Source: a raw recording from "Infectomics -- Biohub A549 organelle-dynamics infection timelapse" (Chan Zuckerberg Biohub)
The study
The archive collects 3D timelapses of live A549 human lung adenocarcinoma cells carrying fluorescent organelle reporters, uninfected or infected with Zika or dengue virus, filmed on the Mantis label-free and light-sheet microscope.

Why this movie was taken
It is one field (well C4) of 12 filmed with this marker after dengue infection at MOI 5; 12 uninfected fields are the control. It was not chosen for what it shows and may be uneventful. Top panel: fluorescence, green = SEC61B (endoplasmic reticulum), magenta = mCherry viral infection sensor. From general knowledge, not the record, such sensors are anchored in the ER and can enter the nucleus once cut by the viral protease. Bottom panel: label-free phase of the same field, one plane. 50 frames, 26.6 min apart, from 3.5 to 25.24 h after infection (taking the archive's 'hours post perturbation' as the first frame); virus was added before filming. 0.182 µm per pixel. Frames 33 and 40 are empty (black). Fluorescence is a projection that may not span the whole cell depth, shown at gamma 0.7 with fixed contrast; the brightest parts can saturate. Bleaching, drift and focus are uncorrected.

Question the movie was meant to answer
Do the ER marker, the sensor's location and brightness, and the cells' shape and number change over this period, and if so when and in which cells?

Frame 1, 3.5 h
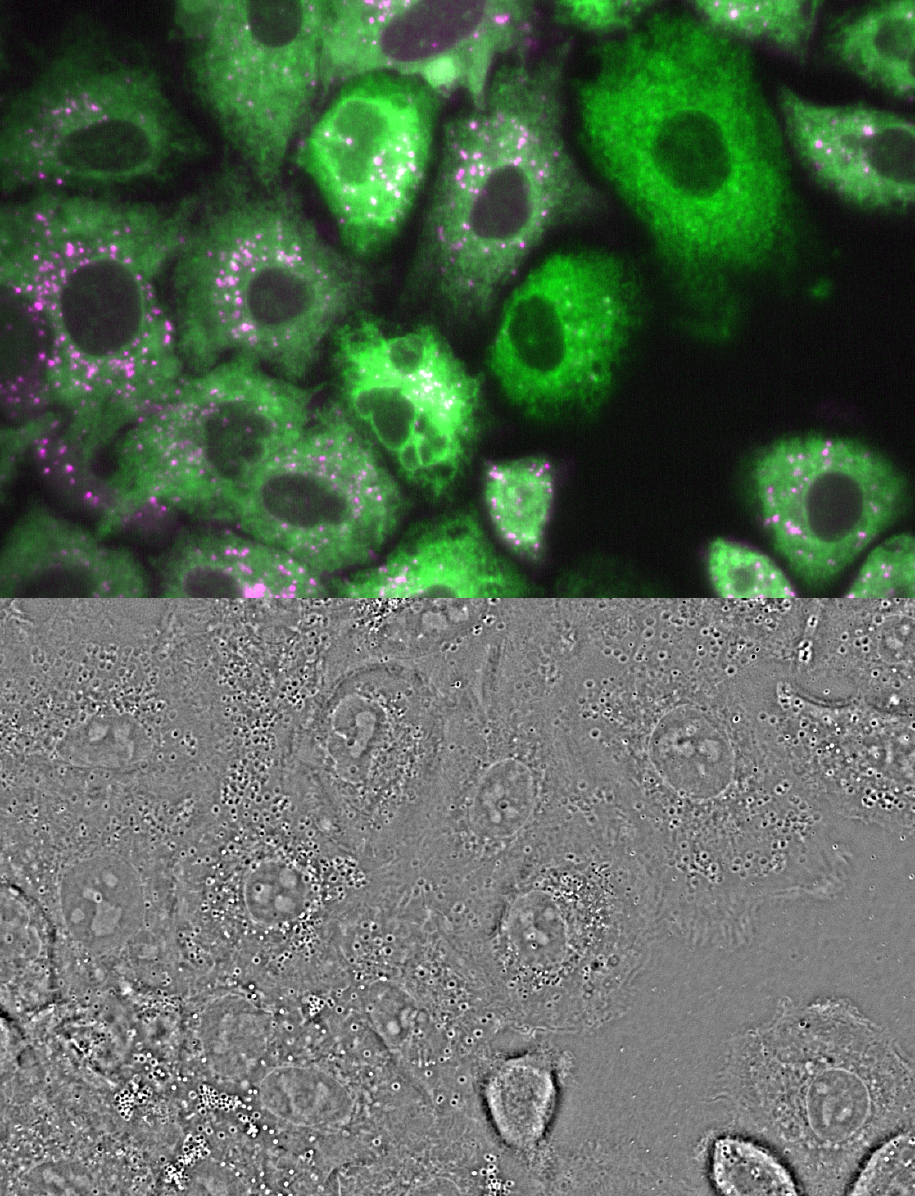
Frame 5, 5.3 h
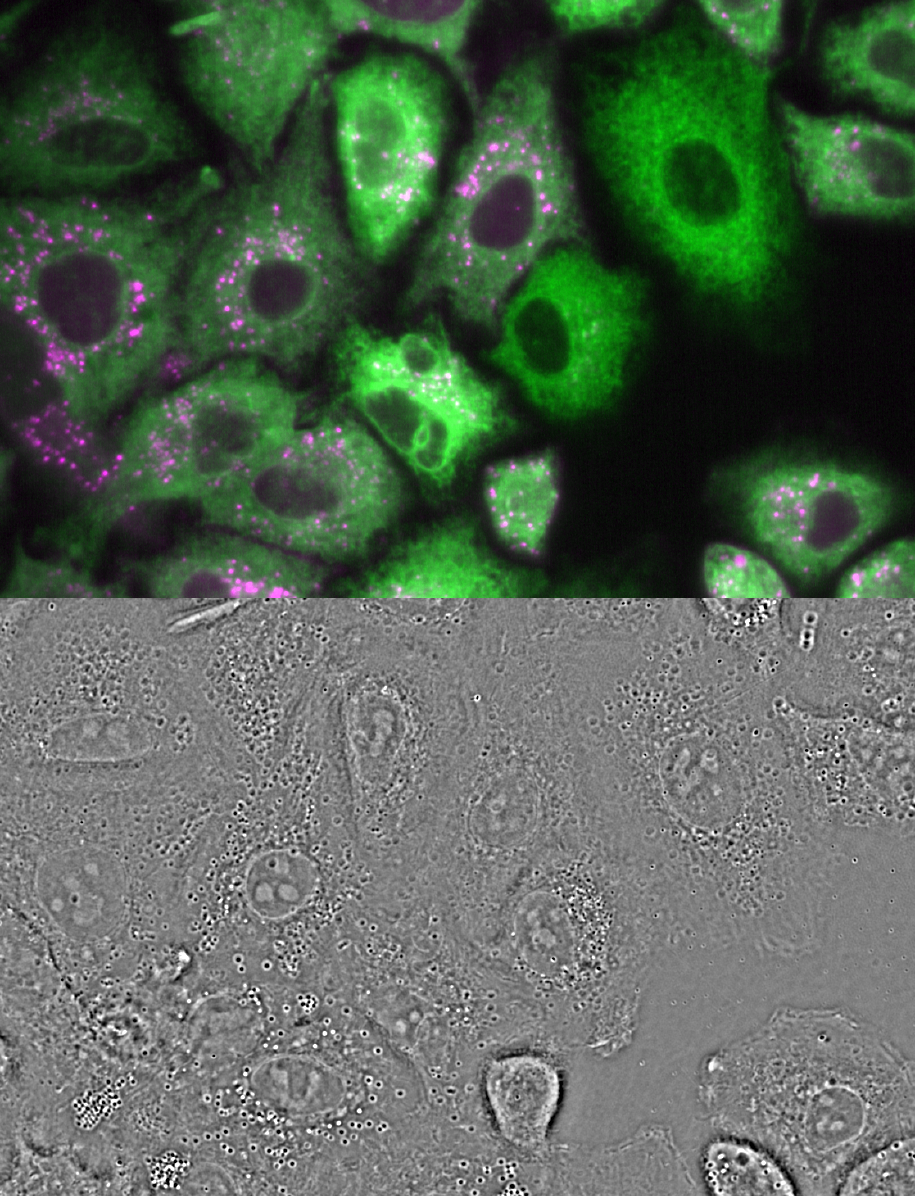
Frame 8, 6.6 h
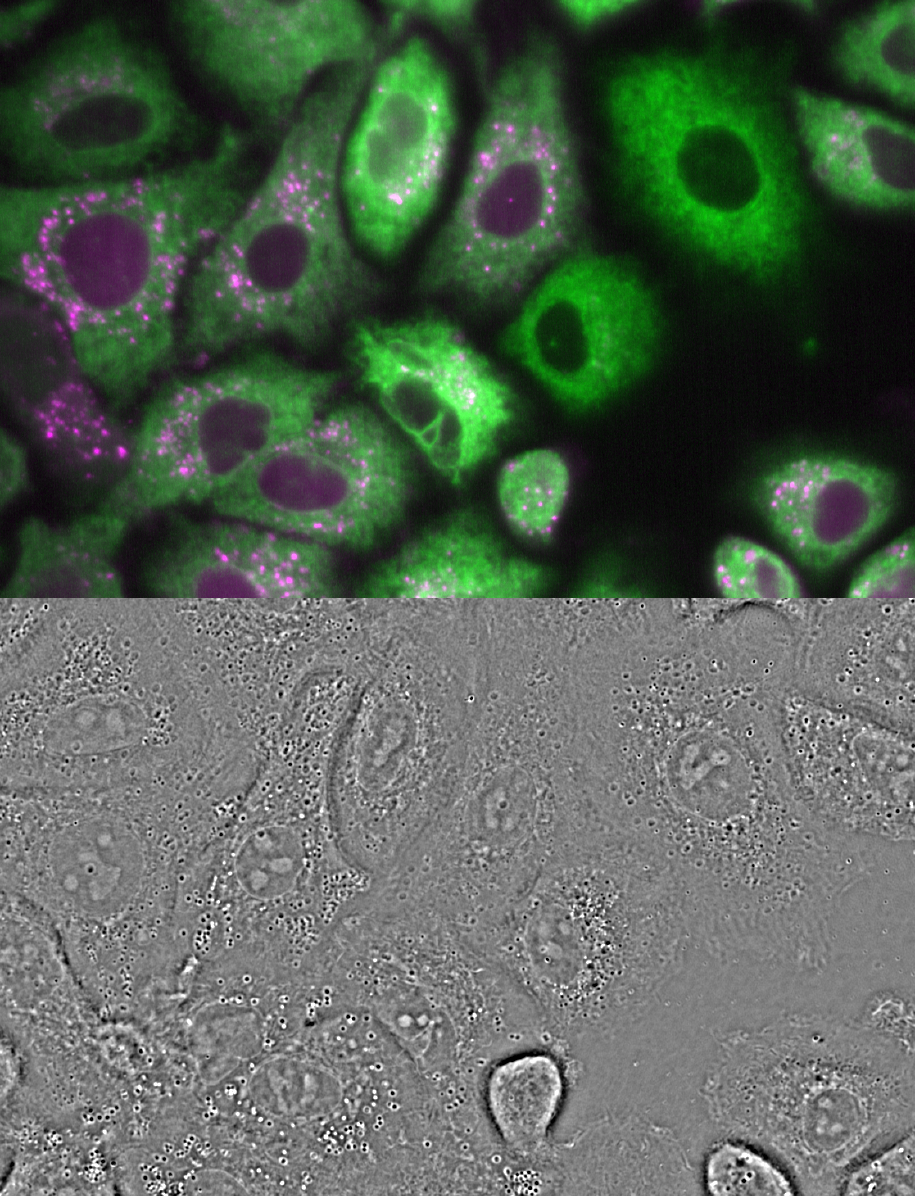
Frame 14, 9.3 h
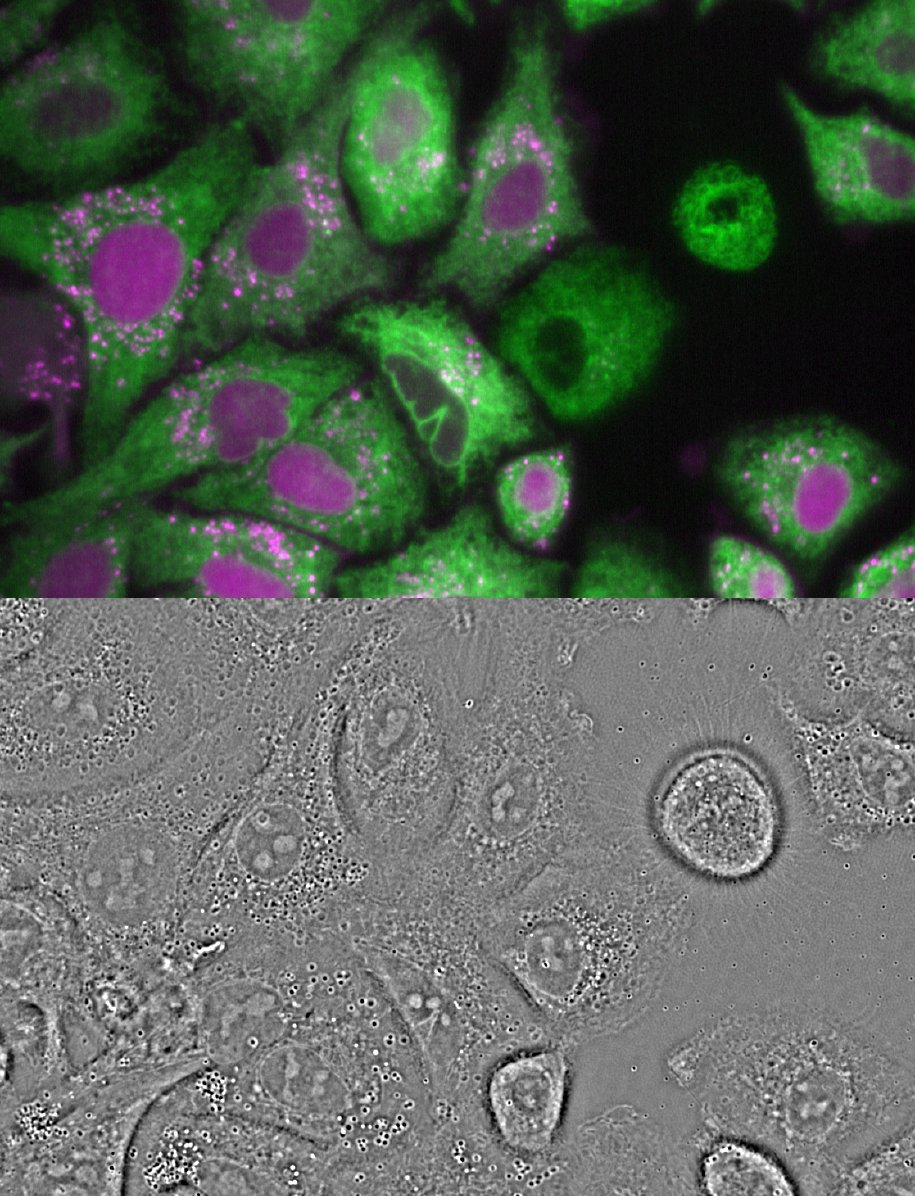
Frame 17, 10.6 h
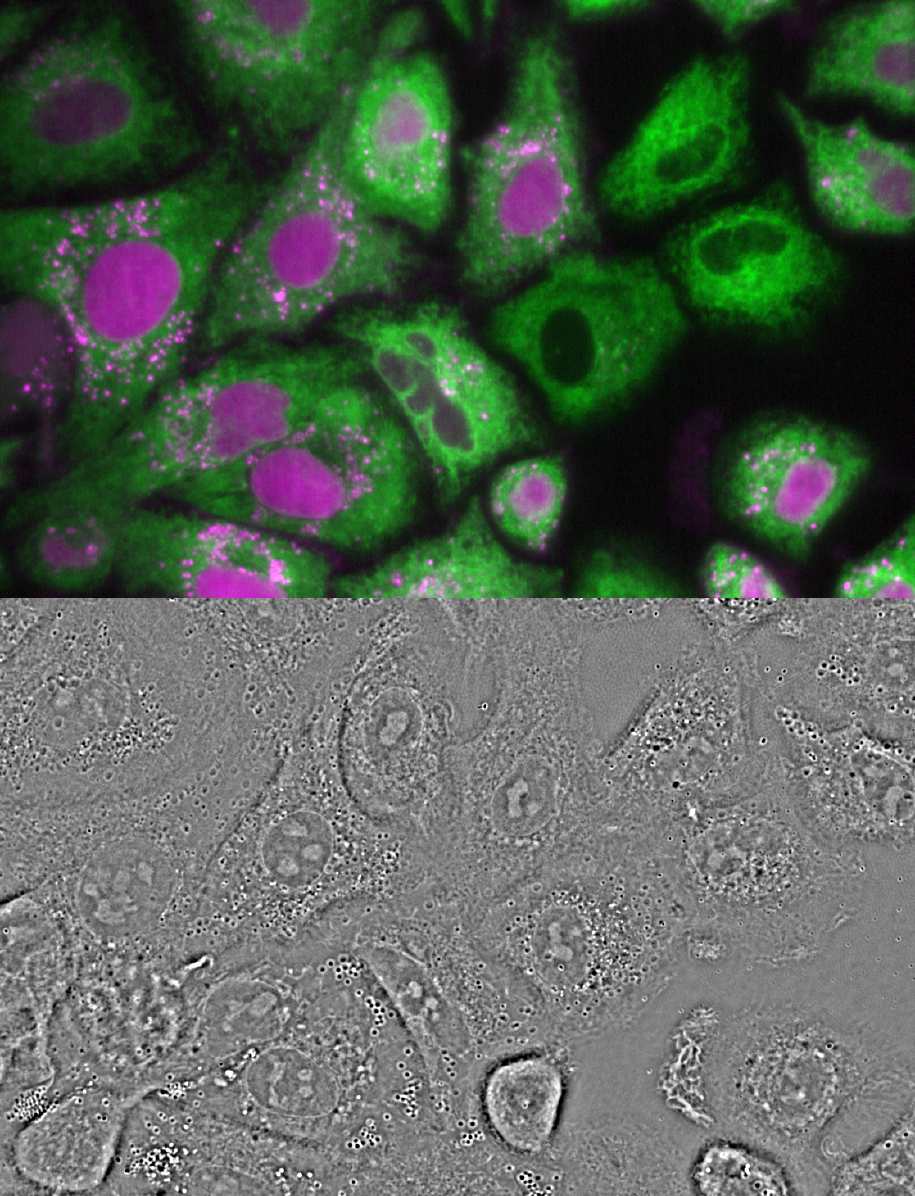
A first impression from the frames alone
All the sensor-poor cells die, while many strongly mCherry-positive neighbours survive. Seen: the undivided cell collapses by 13.7 h, the right-hand daughter by 21.7 h and its sister by 24.4 h, so none of this group is left. Several cells with bright nuclear mCherry stay spread to 25.2 h. Known: nuclear sensor signal reports protease activity only where the sensor is expressed, so these cells may be infected unseen. Inference: the link between low sensor and death could reflect high SEC61B load, gap-edge position, harm passed between touching neighbours, or an uncleaved sensor pool acting as a decoy substrate that slows the protease elsewhere. The decoy idea is speculative, but it would mean the reporter changes the outcome it measures. The group is small and related by contact, so chance is a real alternative.

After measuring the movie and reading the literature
Sensor-lacking cells die more often after dengue
In three fields of one dengue-infected well, 6 of 7 cells lacking the red infection sensor had died or begun to collapse by 25 hours against 19 of 61 sensor-carrying cells, but the 7 come from only about 5 lineages and sensor-free cells in another dengue well mostly survived, so nothing shows that the sensor protects cells.

First, what the claim needs and does not have: proof that the sensor-null cells and the B2 cells were infected, null cells in an uninfected well, a second sensor well, and a cleavage-dead sensor. None is available here. The tests that could be run either went against the causal idea or were neutral.

The deaths themselves are real. Beside the gap in the main movie, one sensor-null cell shrinks and blebs at 13.3-13.7 h. Its neighbour divides at about 9.5 h; the daughters collapse at about 21.7 and 24.4 h. All are plain in phase. The cells show no detectable sensor: their nuclei never gain mCherry and their ER red is at the level of a sensor-free well. The sensor therefore says nothing about their infection.

Across three fields of well C4, 6 of 7 null cells were dead or collapsing by 25.2 h, against 19 of 61 sensor-positive cells (p=0.008). My first count, 14 of 56, left out five dying positive cells at edges or before 16 h, among them the earliest death I found. Lineage weakens the contrast: 4 of 5, p=0.046, and 3 of 4 in a uniform cohort from 16 h, p=0.065. Without the movie that suggested the idea it is 3 of 4 against 11 of 41, p=0.08, or 2 of 3 lineages, p=0.20. One null cell in C4_000001 survives, so "all die" holds only in the main movie.

A decoy should make death rise as sensor falls. Among sensor-positive cells death did not track nuclear mCherry, SEC61B or nearby free space, although 14 deaths can exclude only large effects. A decoy also predicts that sensor-free cells die fast. In well B2 about 5 of 47 died after 16 h, no more than C4 positives. B2's infection is unverified: its ER becomes more uneven, unlike the control, but C4's does not, so that measure cannot settle it.

An uninfected field showed no deaths by eye but held no null cell. A general frailty of null cells therefore remains possible.

The nearest paper opened, PMC9640912, found no change in dengue output with a similar reporter. I found no comparison of death in reporter-null and reporter-positive cells of one culture.

The observation stands; its causal reading does not. The likeliest account is a small clustered sample, and the main alternative a death-prone null subpopulation. What remains is practical: in this well, six of the deaths were in cells the sensor could not report on.

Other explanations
(a) Sensor as decoy or otherwise protective: about 7%. For: null cells die more in C4. Against: sensor-free B2 dengue cells die no faster (about 5/47) than C4 sensor-positive cells (14/56, p=0.08, opposite direction); no dose response, though nuclear signal is an imperfect stand-in for starting sensor; the earliest death found was a sensor-bearing cell. B2 infection is unverified. The bright-tail ratio of SEC61B rises in both B2 fields (2.87 to 3.96; 2.55 to 3.20) and is flat in the control (2.88 to 2.71), which hints at a virus effect, but it stays flat or falls in C4 (3.04 to 3.03; 2.96 to 2.47; 3.50 to 2.31), so it cannot certify infection.
(b) Distinct death-prone sensor-null subpopulation (other derivation or silenced transgene): about 20%. For: a discrete class at essentially zero. Against: B2 cells lack sensor and mostly survive; origin unknown; uninfected null cells not available.
(c) High SEC61B: under 5%. Null cells 0.13-0.33 lie inside the positive range 0.05-0.56.
(d) Gap-edge position: under 5%. Null cells 0.22-0.34 free area, somewhat above the positive median (about 0.2), but death does not vary with it: 5/19, 5/19, 4/18.
(e) Harm between touching neighbours: untested. The main daughters die about 8 and 11 h after the cell one of them touched.

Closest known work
PMC9640912 (opened at passages), nearest: ER-anchored, protease-cleaved reporter FlavER. Same: sensor principle and live ER imaging in dengue. Differs: Huh7 and U2OS cells, another construct, MOI 0.1. It reports no difference in dengue output between wild-type and FlavER cells over 48 h (Figure 3A by its caption), which argues against a strong decoy effect. In the passages returned it does not compare death of reporter-null and reporter-positive cells; that comparison, here 6/7 against 19/61 in one well, is all that is left as new.
PMC12336820 (opened at passages): FlavER variants; faster cleavage at NS4A|2K of the viral polyprotein prevents virus recovery. No decoy or cell-fate test in the passages returned.
PMC5697845 (not opened, abstract): NS3-activated nuclear Cre sensor.
PMC8310316 (not opened, abstract): single-cell live imaging of virus cytopathic effect.
PMC7039541: not in the open collection.

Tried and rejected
Artefacts: deaths are seen in the single-plane phase panel, so neither the fluorescence projection, dim or empty frames, bleaching nor fixed contrast could produce them. A projection missing part of the cell could hide some sensor, but the ER is in view in the same cells, their nuclei stay dark for hours while neighbours light up, and the red level matches sensor-free cells. Gamma and 8-bit compression could hide a very faint sensor; saturation touches only the brightest positive nuclei (1.000). Excerpting matters: 50 timepoints of small fields lose edge cells, and my first cell list left out dying positive cells, which inflated the contrast (corrected). The finding was chosen because all three main-movie cells died, a selection bias; the other fields alone give p=0.08.
Rejected or weakened: SEC61B load, edge position, dose response within positive cells.
Tests that cannot be run here: infection status of null and B2 cells (stain), null cells in uninfected wells, mutated-site sensor, lineage before frame 1, independent wells. Counts in B2 are approximate and by eye.

